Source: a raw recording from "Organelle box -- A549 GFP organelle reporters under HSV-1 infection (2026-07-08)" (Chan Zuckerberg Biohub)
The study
Live A549 human lung adenocarcinoma cells, each well carrying one GFP-tagged organelle marker, were left uninfected or given mCherry-tagged herpes simplex virus 1 (HSV-1) at MOI 3 and filmed on a spinning-disk confocal. The collection covers five organelle markers; with this one, 32 infected fields (wells B4, C4) and 18 uninfected control fields (wells A4, D4) were filmed.

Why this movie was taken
It is one infected field from well C4, not chosen for what it shows, so it may be uneventful. Four panels: top left, GFP-PEX3 (peroxisomes), a maximum projection that may not span the whole cell depth; top right, label-free phase computed from brightfield, one plane; bottom left, the virus's mCherry, which reports infected cells, one plane; bottom right, Hoechst (DNA), one plane. Seven frames, at 0, 3, 6, 9, 12, 15 and 18 h after virus was added; 0.351 µm per pixel. Contrast is fixed, with gamma 0.7 for fluorescence; the brightest parts can saturate. There is no correction for bleaching, drift or focus. Cells can move, divide or detach unseen between frames.

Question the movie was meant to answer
Over 18 h after virus is added, do the peroxisome signal, cell shape, nuclei and viral mCherry change, and if so when and in which cells?

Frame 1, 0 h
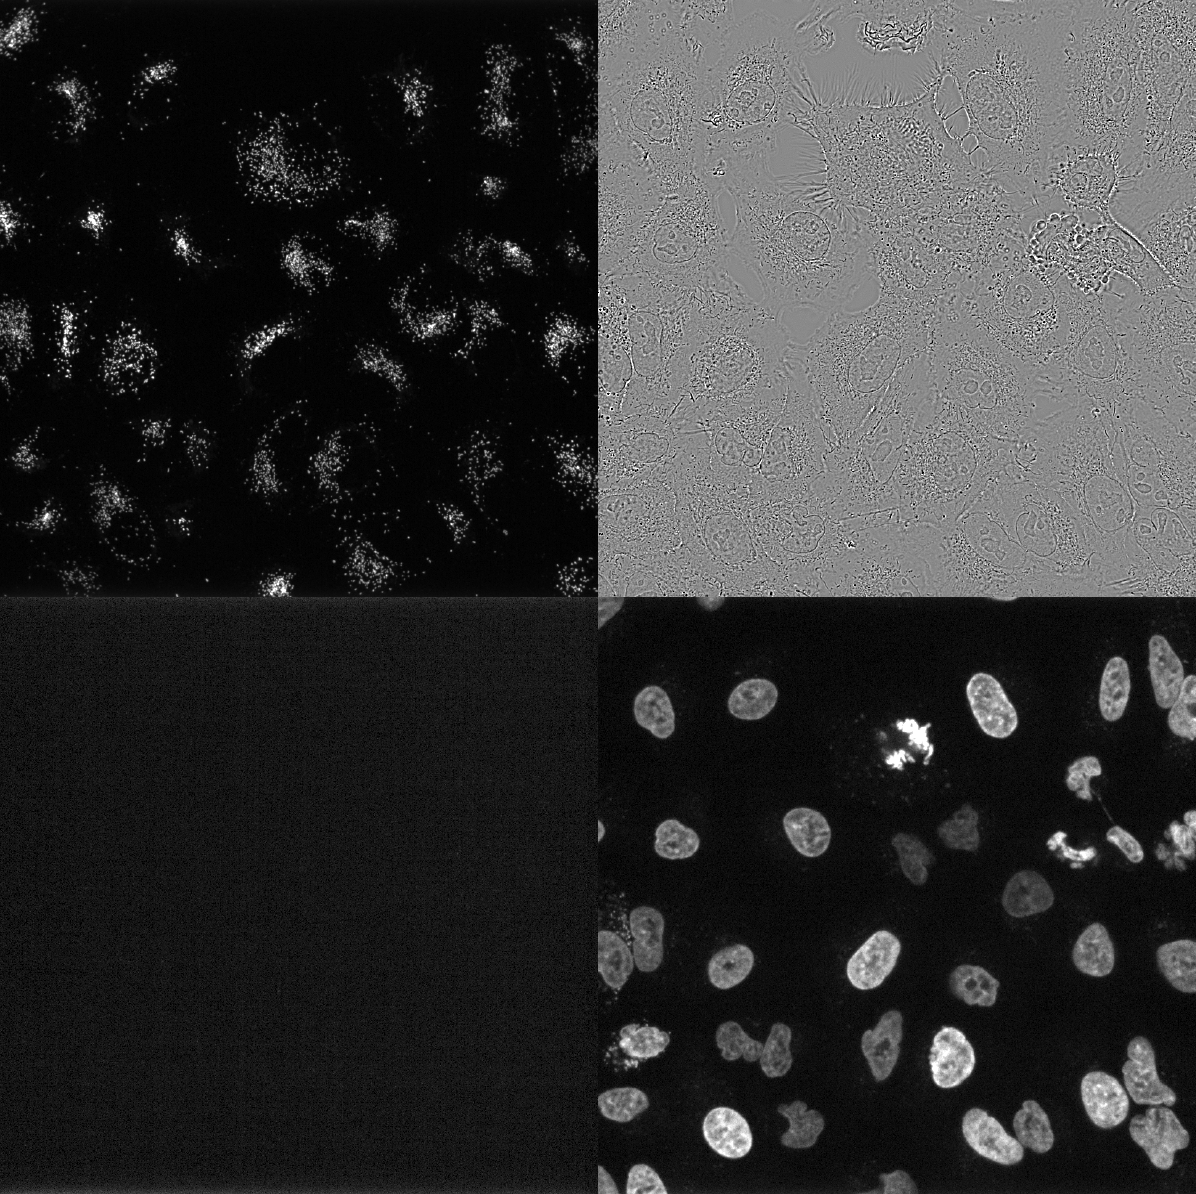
These are A549 lung epithelial cells, spread as a patchy monolayer, and the experiment asks how HSV-1 remodels their peroxisomes. PEX3 sits in the peroxisomal membrane and helps bring in other membrane proteins, so each GFP-PEX3 dot is essentially one peroxisome, or a few too close to resolve. Peroxisomes break down very-long-chain fatty acids and peroxide, make ether lipids and host the antiviral adaptor MAVS, whose peroxisomal signalling HSV-1 can dampen (PMC5320731). From other work, HSV-1 delivers its DNA to the nucleus within hours, builds replication compartments there and usually rounds up the cell later.

At 0 h no cell shows viral mCherry above background, as expected before viral genes are expressed; virus may already be bound or entering, unseen. Most cells are flat, with intact interphase nuclei and visible nucleoli, and their peroxisomes are discrete dots gathered beside the nucleus, probably along microtubules.

The culture already has division defects. One large spread cell has clumped, intensely Hoechst-bright chromatin and no clear nuclear outline, with peroxisomes scattered through its cytoplasm, probably an abnormal mitosis. A blebbing cell with condensed, ragged chromatin could be finishing a division or dying, and beside it a thin DNA thread joins two nuclei, suggesting failed chromosome separation. Several nuclei are lobed. Uninfected wells also contain lobed nuclei and mitotic figures at 0 h, so these are not viral effects, and similar ones later will need caution.

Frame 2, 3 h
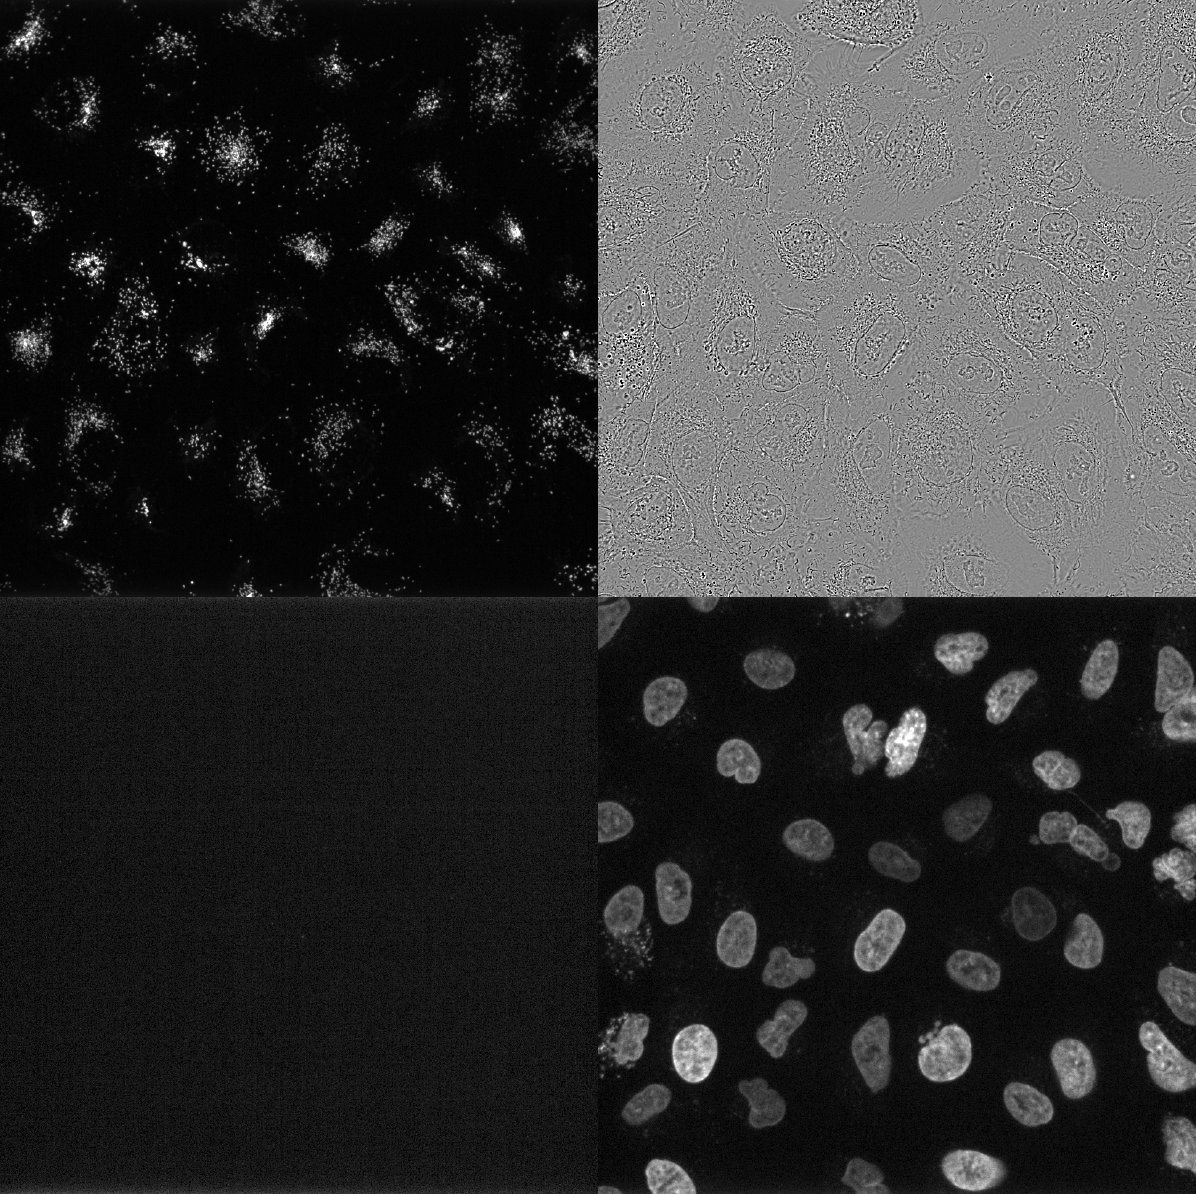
The cells still behave like a motile, dividing A549 culture, with no visible sign of infection. Viral mCherry remains at background, and most nuclei keep their normal interphase texture. Virus may already have entered, but reporter protein is not yet detectable.

The large cell with clumped chromatin has apparently left mitosis: two abutting nuclei now occupy its place, one deeply lobed, with no visible cell border between them. Its scattered peroxisomes now form two groups, one on the far side of each nucleus. These could be daughters not yet separated or one cell that failed to divide its cytoplasm; a neighbour's nucleus crawling in is less likely but cannot be excluded. The lobing suggests its chromosomes segregated imperfectly.

Where the blebbing cell lay, two decondensed nuclei with small satellite bodies, probably micronuclei, now sit among flat, spread cells, so that cell was probably dividing. Detachment of a dead cell between frames is less likely. The thin DNA bridge nearby persists.

Cells have crawled and spread, so the bare gaps in the monolayer shrink from about 15% to 10% of the field. Elsewhere, peroxisomes remain discrete and mostly perinuclear, and their total PEX3 signal is unchanged, with no fragmentation or loss attributable to HSV-1.

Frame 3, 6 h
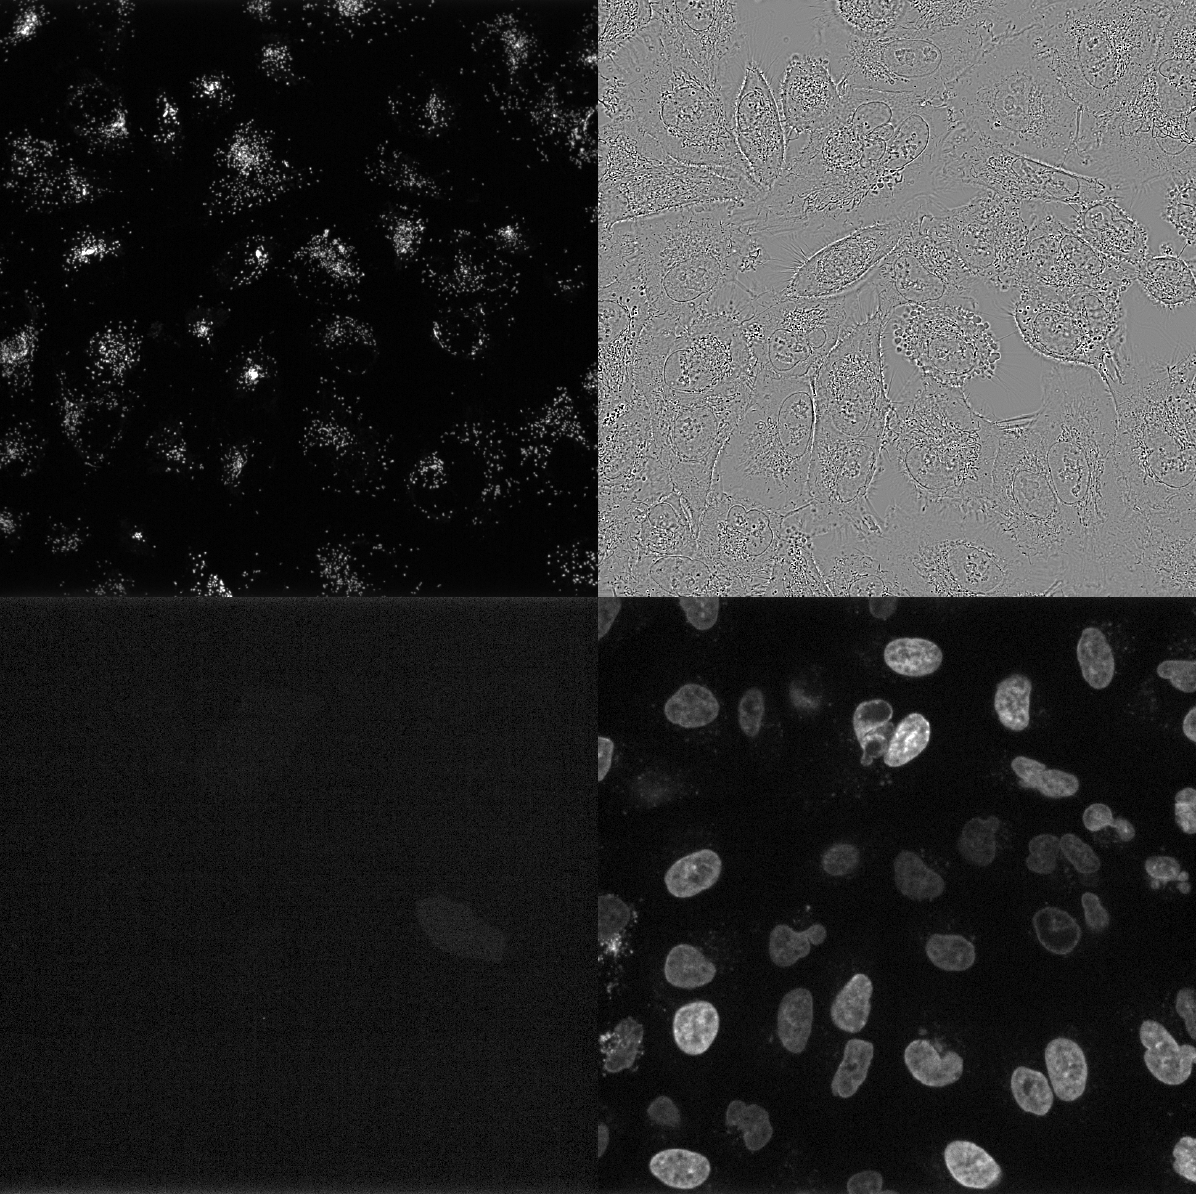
HSV-1 gene expression has become detectable in two cells between 3 and 6 h. In one, viral mCherry is faint but clear across the cell body. In the large post-mitotic cell it is about half as strong, just enough to trace its spread cytoplasm. In the first cell Hoechst now outlines the nuclear rim around a dim, nearly empty interior. This fits viral replication compartments expanding and pushing host chromatin against the envelope, a progression known from other work (PMC6832731), though no viral DNA is labelled here. What appears to be the same nucleus was already dim and smooth at 3 h, so remodelling may have begun before the reporter showed. Its peroxisomes remain discrete dots, mostly bordering the nucleus, without clear loss.

The lobed nucleus of the large cell has also developed dark cavities just as its mCherry appears, so early infection is likely, although its earlier defect may contribute. The nucleus beside it keeps its texture. Peroxisomes around the pair have merged into one cluster, as expected if they share one cytoplasm.

Several mCherry-negative cells have drawn in or become spindle-shaped, one with a scalloped margin yet an ordinary nucleus, so shape alone does not identify infection. The DNA bridge is no longer visible; it may have broken or left the focal plane.

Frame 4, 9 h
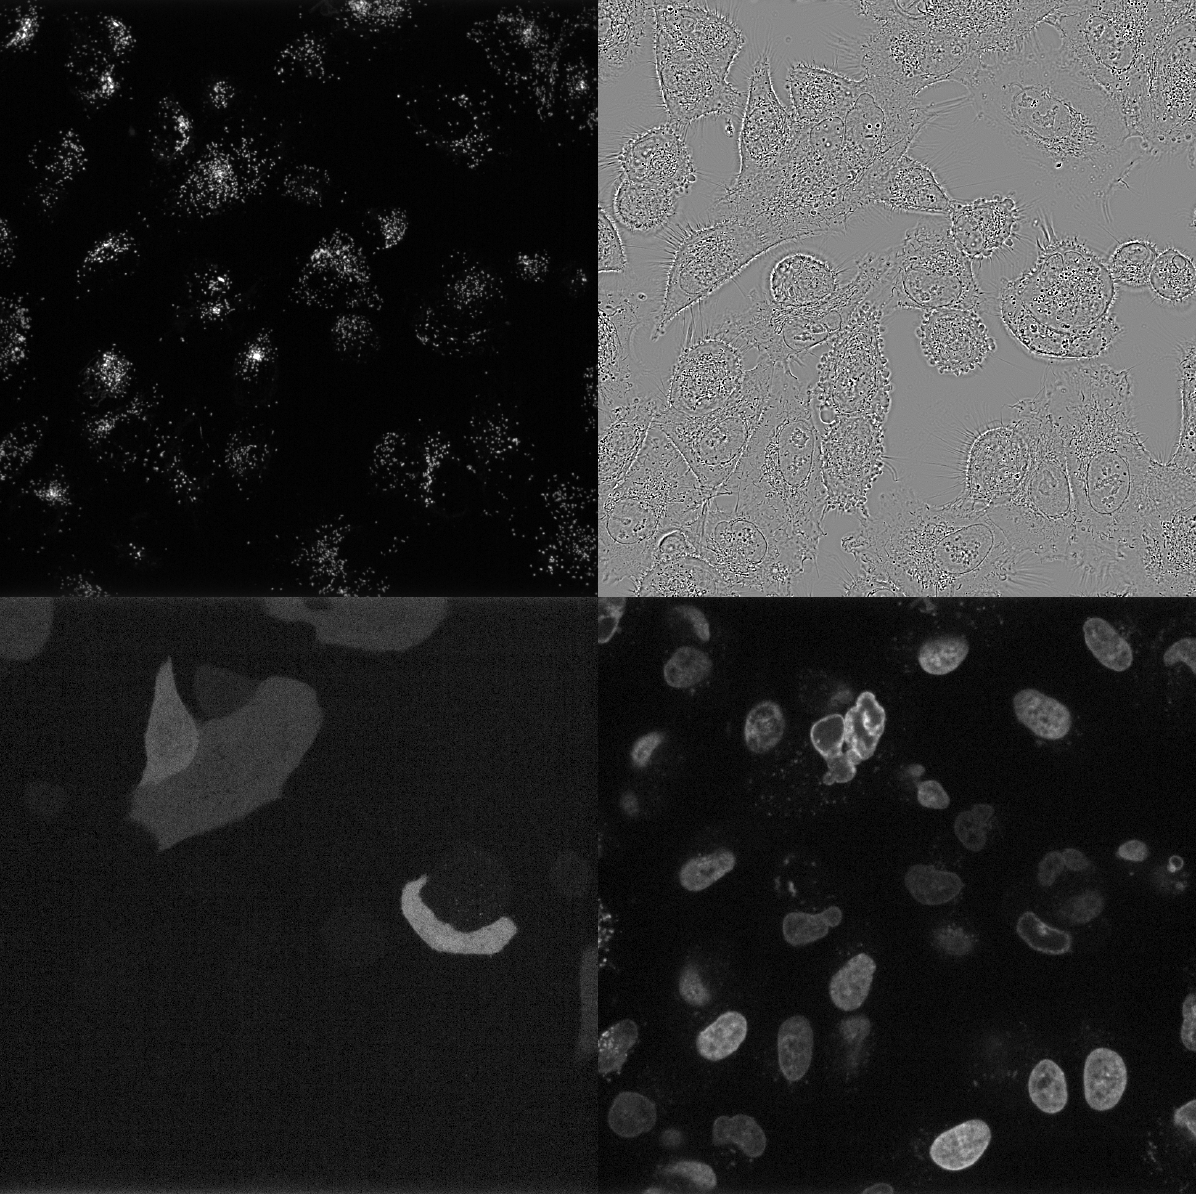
HSV-1 gene expression has spread from two cells to about a quarter of those in the field. Viral mCherry has risen about eleven-fold in the first cell, which now wraps as a crescent around a rounded neighbour, and about eight-fold in the large post-mitotic cell. It has appeared in a tapered cell and several cells at the field edges, and faintly in the rounded neighbour, which also holds a few mCherry specks, and in a blebbing rounded cell nearby. Onset differing by hours between cells is known for HSV-1 even at MOI 5 (PMC5671993) and probably reflects differences in incoming virus or cell state.

In the large cell, mCherry fills one continuous cytoplasm around both post-mitotic nuclei, so it is best read as one binucleate cell, probably after failed cytokinesis. Its second nucleus, textured at 6 h, now also has marginated chromatin around dark cavities, which favours infection over the mitotic defect alone. The tapered cell's nucleus has become mottled, perhaps an earlier stage.

Peroxisomes remain discrete and mostly clustered near nuclei, but PEX3 signal per cell has fallen by roughly 40% since 0 h, against about 2-11% in uninfected fields. Cells without detectable mCherry share the fall. Many cells have retracted or rounded, widening bare gaps to about a quarter of the field, whereas uninfected fields have not opened. Several retracted cells lack clear mCherry; undetected infection is likely, though signals from neighbours could contribute.

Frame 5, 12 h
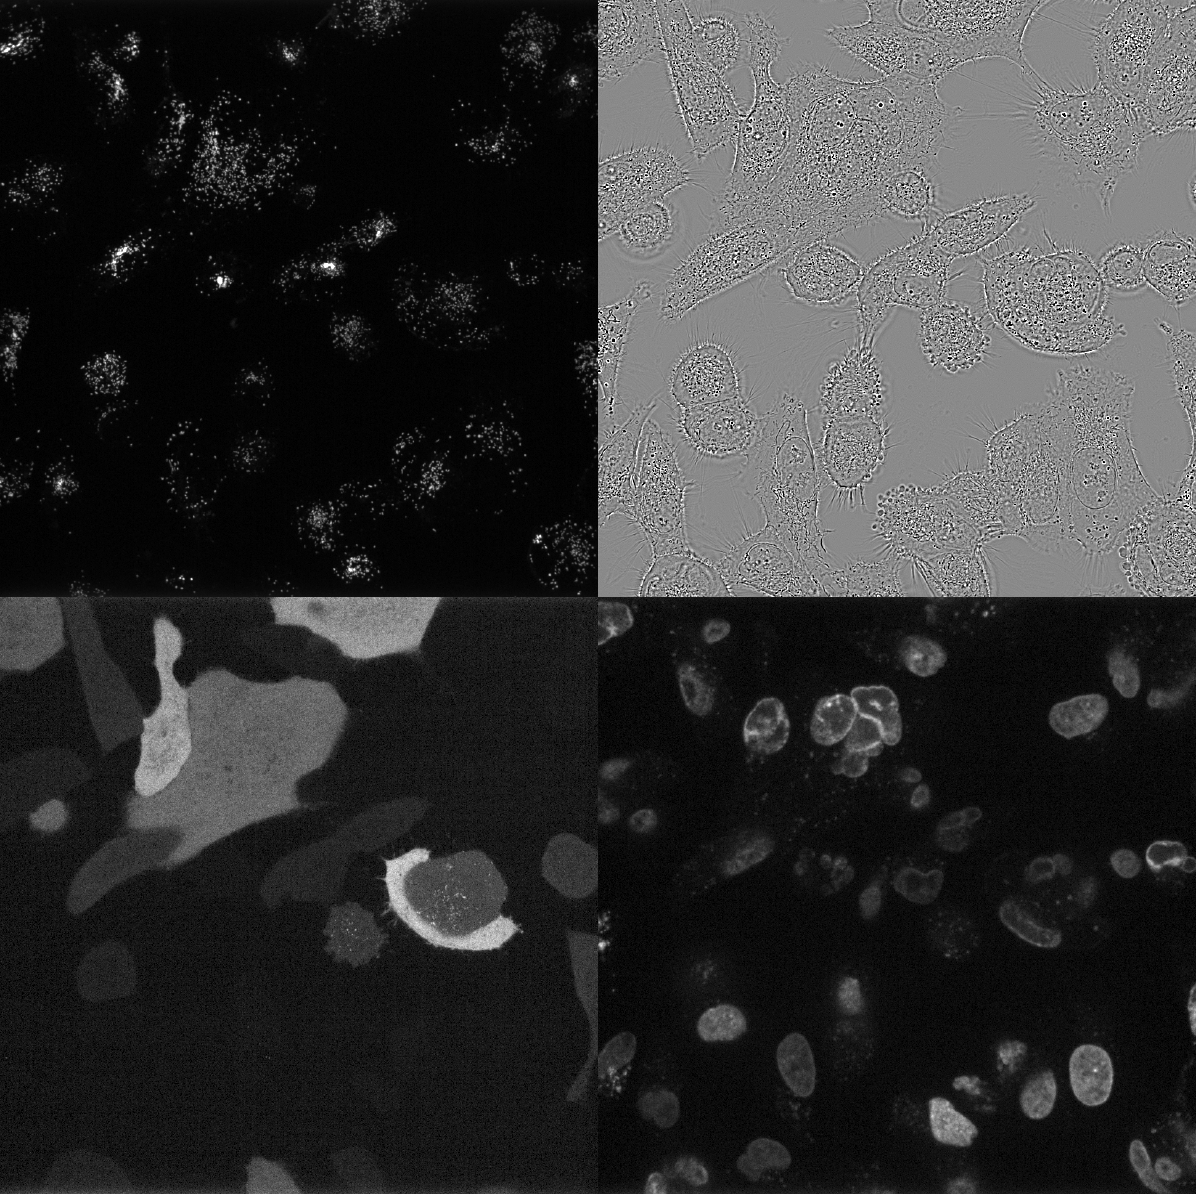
HSV-1 gene expression is accelerating in cells already positive and is now detectable in more than half of the field. Viral mCherry has risen nearly three-fold in the tapered and binucleate cells and about five-fold in the upper-edge cell. The crescent cell has doubled and is very bright. Its rounded neighbour, barely positive at 9 h, has risen about ten-fold, and two spindle-shaped cells have become clearly positive. Late entry, slow onset or spread from neighbours could explain the newcomers.

The tapered cell's mottled nucleus now has a bright chromatin rim around dark cavities, supporting my guess that mottling came first. The binucleate cell's nuclei look fuller, with chromatin squeezed into rims and strands, consistent with expanding replication compartments. Flat cells lacking clear mCherry mostly keep textured nuclei.

Peroxisomes persist as discrete dots even in strongly positive cells, but they are dimmer: the field's total PEX3 signal is now little more than half its 0 h level, while uninfected fields hold theirs. They look more widely dispersed in the binucleate cell but tightly packed in some narrowed cells, where shape may explain the crowding. mCherry specks have multiplied in the rounded neighbour and appeared in the blebbing rounded cell. Uninfected fields essentially lack such specks, so viral protein accumulations are more likely than autofluorescent granules.

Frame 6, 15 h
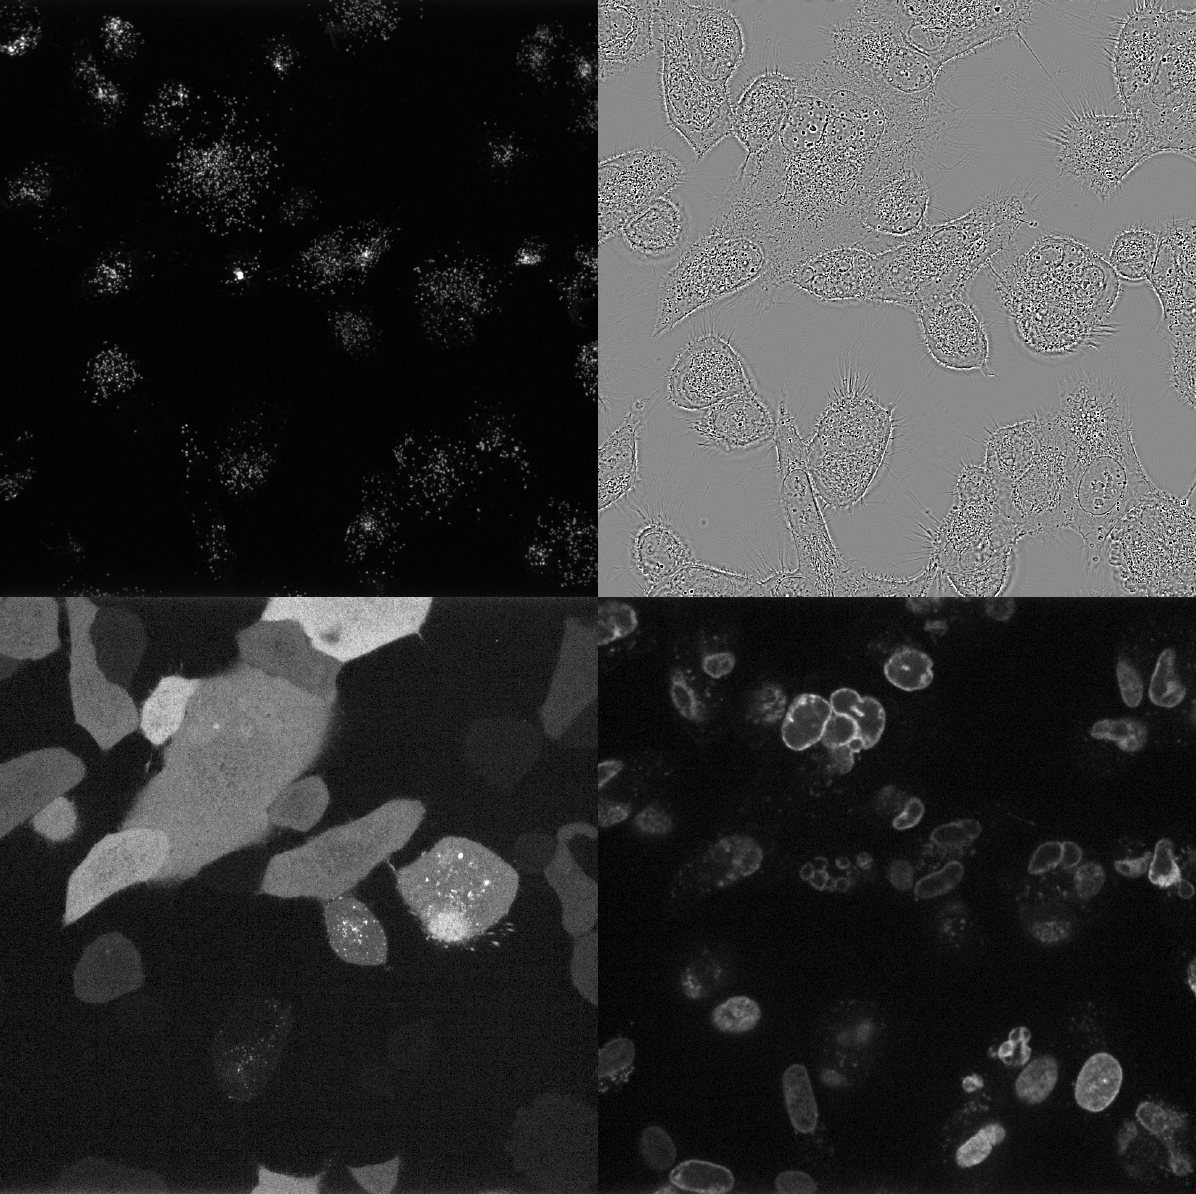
HSV-1 gene expression is now catching up in the late starters while the earliest infected cells change shape. Viral mCherry has risen about six-fold in both spindle-shaped cells and appeared in more neighbours, so most cells are now positive. In the binucleate cell it rose by only about 40%, after nearly tripling in the previous interval, so its reporter is slowing. The tapered cell has withdrawn its long process, and the crescent cell has collapsed into a compact cap with retraction fibres, probably losing adhesion late in infection.

The mCherry specks have grown and brightened in the two rounded cells, and new ones mark an ovoid cell with very little diffuse signal. Uptake of infected-cell debris or lysosomal build-up therefore seems as plausible as viral assembly.

More nuclei show bright rims, but so do small nuclear fragments in a cell with barely detectable mCherry, where either infection or fragmentation could be responsible. Peroxisomes remain discrete and have dispersed as the central spindle cell broadened, supporting shape as a cause of their earlier crowding. The field's total PEX3 signal has slipped to about half its starting level. Several flat, mCherry-poor cells still keep textured nuclei.

